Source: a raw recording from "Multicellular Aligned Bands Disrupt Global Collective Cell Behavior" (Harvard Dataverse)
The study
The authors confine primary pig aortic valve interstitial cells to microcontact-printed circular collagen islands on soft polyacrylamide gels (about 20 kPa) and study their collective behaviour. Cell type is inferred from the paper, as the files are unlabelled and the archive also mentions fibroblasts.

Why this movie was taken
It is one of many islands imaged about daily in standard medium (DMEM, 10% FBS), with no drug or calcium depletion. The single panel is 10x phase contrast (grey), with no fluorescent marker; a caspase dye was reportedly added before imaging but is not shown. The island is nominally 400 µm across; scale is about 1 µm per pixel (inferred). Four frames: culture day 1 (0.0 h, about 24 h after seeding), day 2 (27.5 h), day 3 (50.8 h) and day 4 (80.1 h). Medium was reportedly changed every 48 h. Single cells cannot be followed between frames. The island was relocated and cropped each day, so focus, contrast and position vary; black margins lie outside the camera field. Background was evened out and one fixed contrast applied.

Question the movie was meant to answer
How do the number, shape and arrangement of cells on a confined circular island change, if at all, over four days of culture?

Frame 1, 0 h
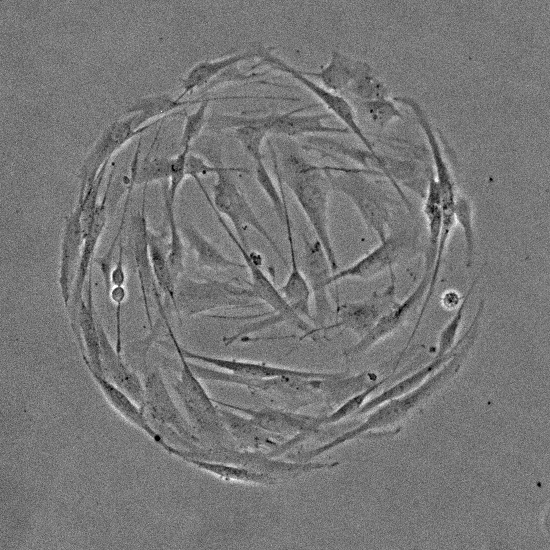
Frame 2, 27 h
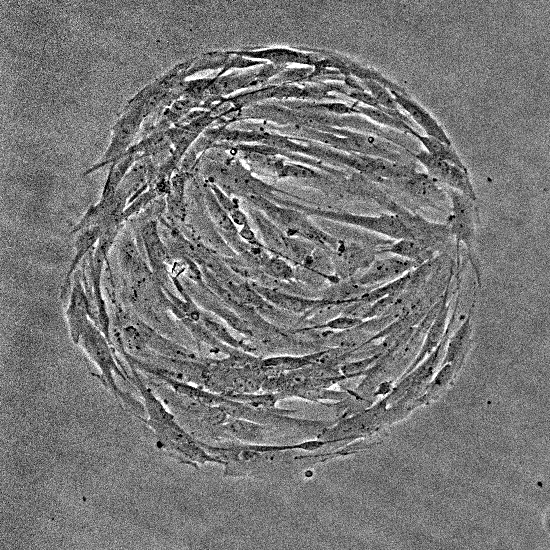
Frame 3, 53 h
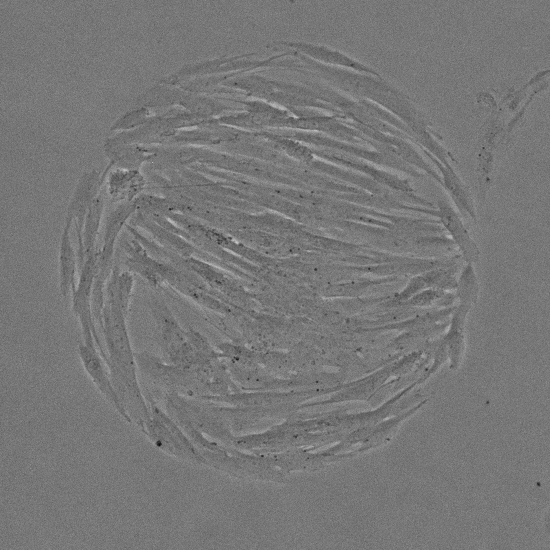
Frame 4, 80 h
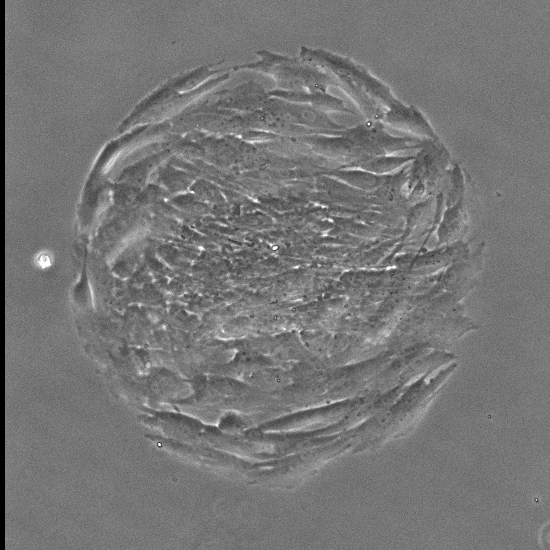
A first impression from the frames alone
Interior breaks into a fine mosaic while the rim bands and long-range axis survive. Seen: at 53 h the interior is long parallel cells. At 80 h the left and central interior is short outlines and fine bright streaks, much shorter than the earlier cells, while elongated cells still curve along the top and bottom. Coherence fell by about a third (earlier notes) but overall alignment stayed near 0.8. Simple disordering should also weaken the long-range axis. A regional, short-wavelength texture on a kept axis fits better with layering, buckling or shortening of a still-oriented sheet, or creasing of the soft gel surface (inference). The background does not explain it. Two sister islands also lost coherence at 80 h while keeping direction, so it is not a one-off, but the focal plane differs at this visit.

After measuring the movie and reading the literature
Island centre turns fine-grained; rim cells stay long
In all three islands of heart-valve cells pictured on day 4, the long parallel outlines in the middle had given way to a finer, shorter-grained texture running roughly the same way, but all three were imaged at one visit with changed focus, and the cause is untested.

Three islands have a day-4 picture, and in 3 of 3 the interior loses local order: coherence 0.65 to 0.41 in 8-1, 0.64 to 0.46 in 6-2, and a weaker 0.64 to 0.54 in 5-2. All come from a single visit whose focus differed, so this is repetition across islands only. No focus series, nuclei or gel beads exist, so the cause is untested.

What is seen: long parallel cells at day 3 become short outlines and fine bright streaks. Interior streaks shorten in 3 of 3 islands, rim streaks in essentially none. Interior alignment falls in 8-1 (0.91 to 0.82) and rises in the other two. Qualifications: the 8-1 rim also loses some coherence (0.68 to 0.56), the 8-1 axis turns by more than the dish does, and the lower right of the 8-1 interior was already low on day 3.

Could the image make it? Blur, noise and crude defocus of day 3 do not reach the day-4 coherence of 8-1 or 6-2; for 5-2 the margin is thin. Flattening and contrast scaling should not create a texture limited to the interior (inference). Single frames are used, with no projection.

I then tested the reader's first cause, layering. Two superposed copies of the day-3 sheet within 20 degrees do not lower coherence enough in any island, and crossing them enough to do so in 8-1 costs the long-range axis. Only 5-2 is matched, at about 30-45 degrees. The texture therefore needs shorter structures, not just a second parallel sheet of the same cells. An uneven height is suggested: the interior/rim fine-detail ratio is 2.0-3.0 at day 4 against 0.8-1.4 earlier, and in 5-2 a central mark fades to a ring while one near the rim does not. Both are indirect, because a finer texture raises the ratio by itself and the mark evidence is one pair. Creasing is unlikely: about 36% compression is needed against about 1% measured off-axis in 5-2.

The nearest known result is post-confluence thickening with kept orientation in myoblast sheets, and loss of elongation in confined fibroblasts. What remains is a regional variant in valve cells. The source paper could not be opened and may already describe it. The observation stands; its mechanism does not yet.

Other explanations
1) Flat sheet with truly shorter or crowded cells, about 20%. For: short closed outlines at left in 8-1. Against: in 5-2 much of the grain is only a few px, finer than cells. 2) Matrix, debris or surface ruffles over or under long cells that are still there, about 12%; not separable in these images. 3) Focus or optics at this visit, acting on a little-changed sheet, about 12%. For: one visit, focus known to differ, 5-2 margin thin. Against: modelled blur and defocus do not reach the 8-1 and 6-2 values. 4) Plain parallel layering of unchanged long cells, about 4%: the additive model fails in 8-1 and 6-2. 5) Gel creasing, about 2%: creases need about 36% compression, while one pair of marks in 5-2 moved about 1% closer (192.1 to 190.0 px); that pair lies about 30 degrees off the cell axis and does not test the inner patch alone.

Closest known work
Nearest, PMC10019763 (opened): myoblast sheets thicken after confluence, including 'parallel bilayering', where cells short of space insert and keep orientation; it cites parallel layering in skin fibroblasts and other multilayers in small confined domains. Same: spindle cells, past confluence, kept axis. Differs: unconfined myoblasts, and my additive model says parallel layering alone does not reproduce this texture. PMC8478414 (opened): confined rat embryonic fibroblasts become compact and less elongated by 48 h and condense to the centre on soft posts; same: circular island, loss of elongation; differs: boundary cells turn radial, whereas here the rim stays circumferential. PMC10372565 (opened): fibroblasts align less well as they pack past confluence. PMC5799209 (opened): crease threshold only. Left as new: the regional pattern, short-grained centre with a long-celled circumferential rim, in valve cells, in 3 islands; unchecked against the source paper.

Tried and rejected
Parallel layering of the day-3 sheet was modelled and rejected for 8-1 and 6-2; my first draft favoured it. An automatic outline was shifted by a floating cell in main frame 4 and replaced by hand-set circles, which affects exact region limits. Noise: interior signal-to-noise is 4.5 and 4.3 at days 3 and 4 in 8-1, and added noise lowers coherence only to 0.59. Streak length from the defocus model discarded, since z=0 shortens it. A gain-2.5 view of frame 3 was washed out. Direction of the focus shift could not be fixed from mark polarity. Background flattening, fixed contrast and cropping are per frame: they could change contrast but coherence is a ratio unaffected by uniform gain; they cannot by themselves make a texture confined to the interior (inference). There is no projection or averaging in the files as described.

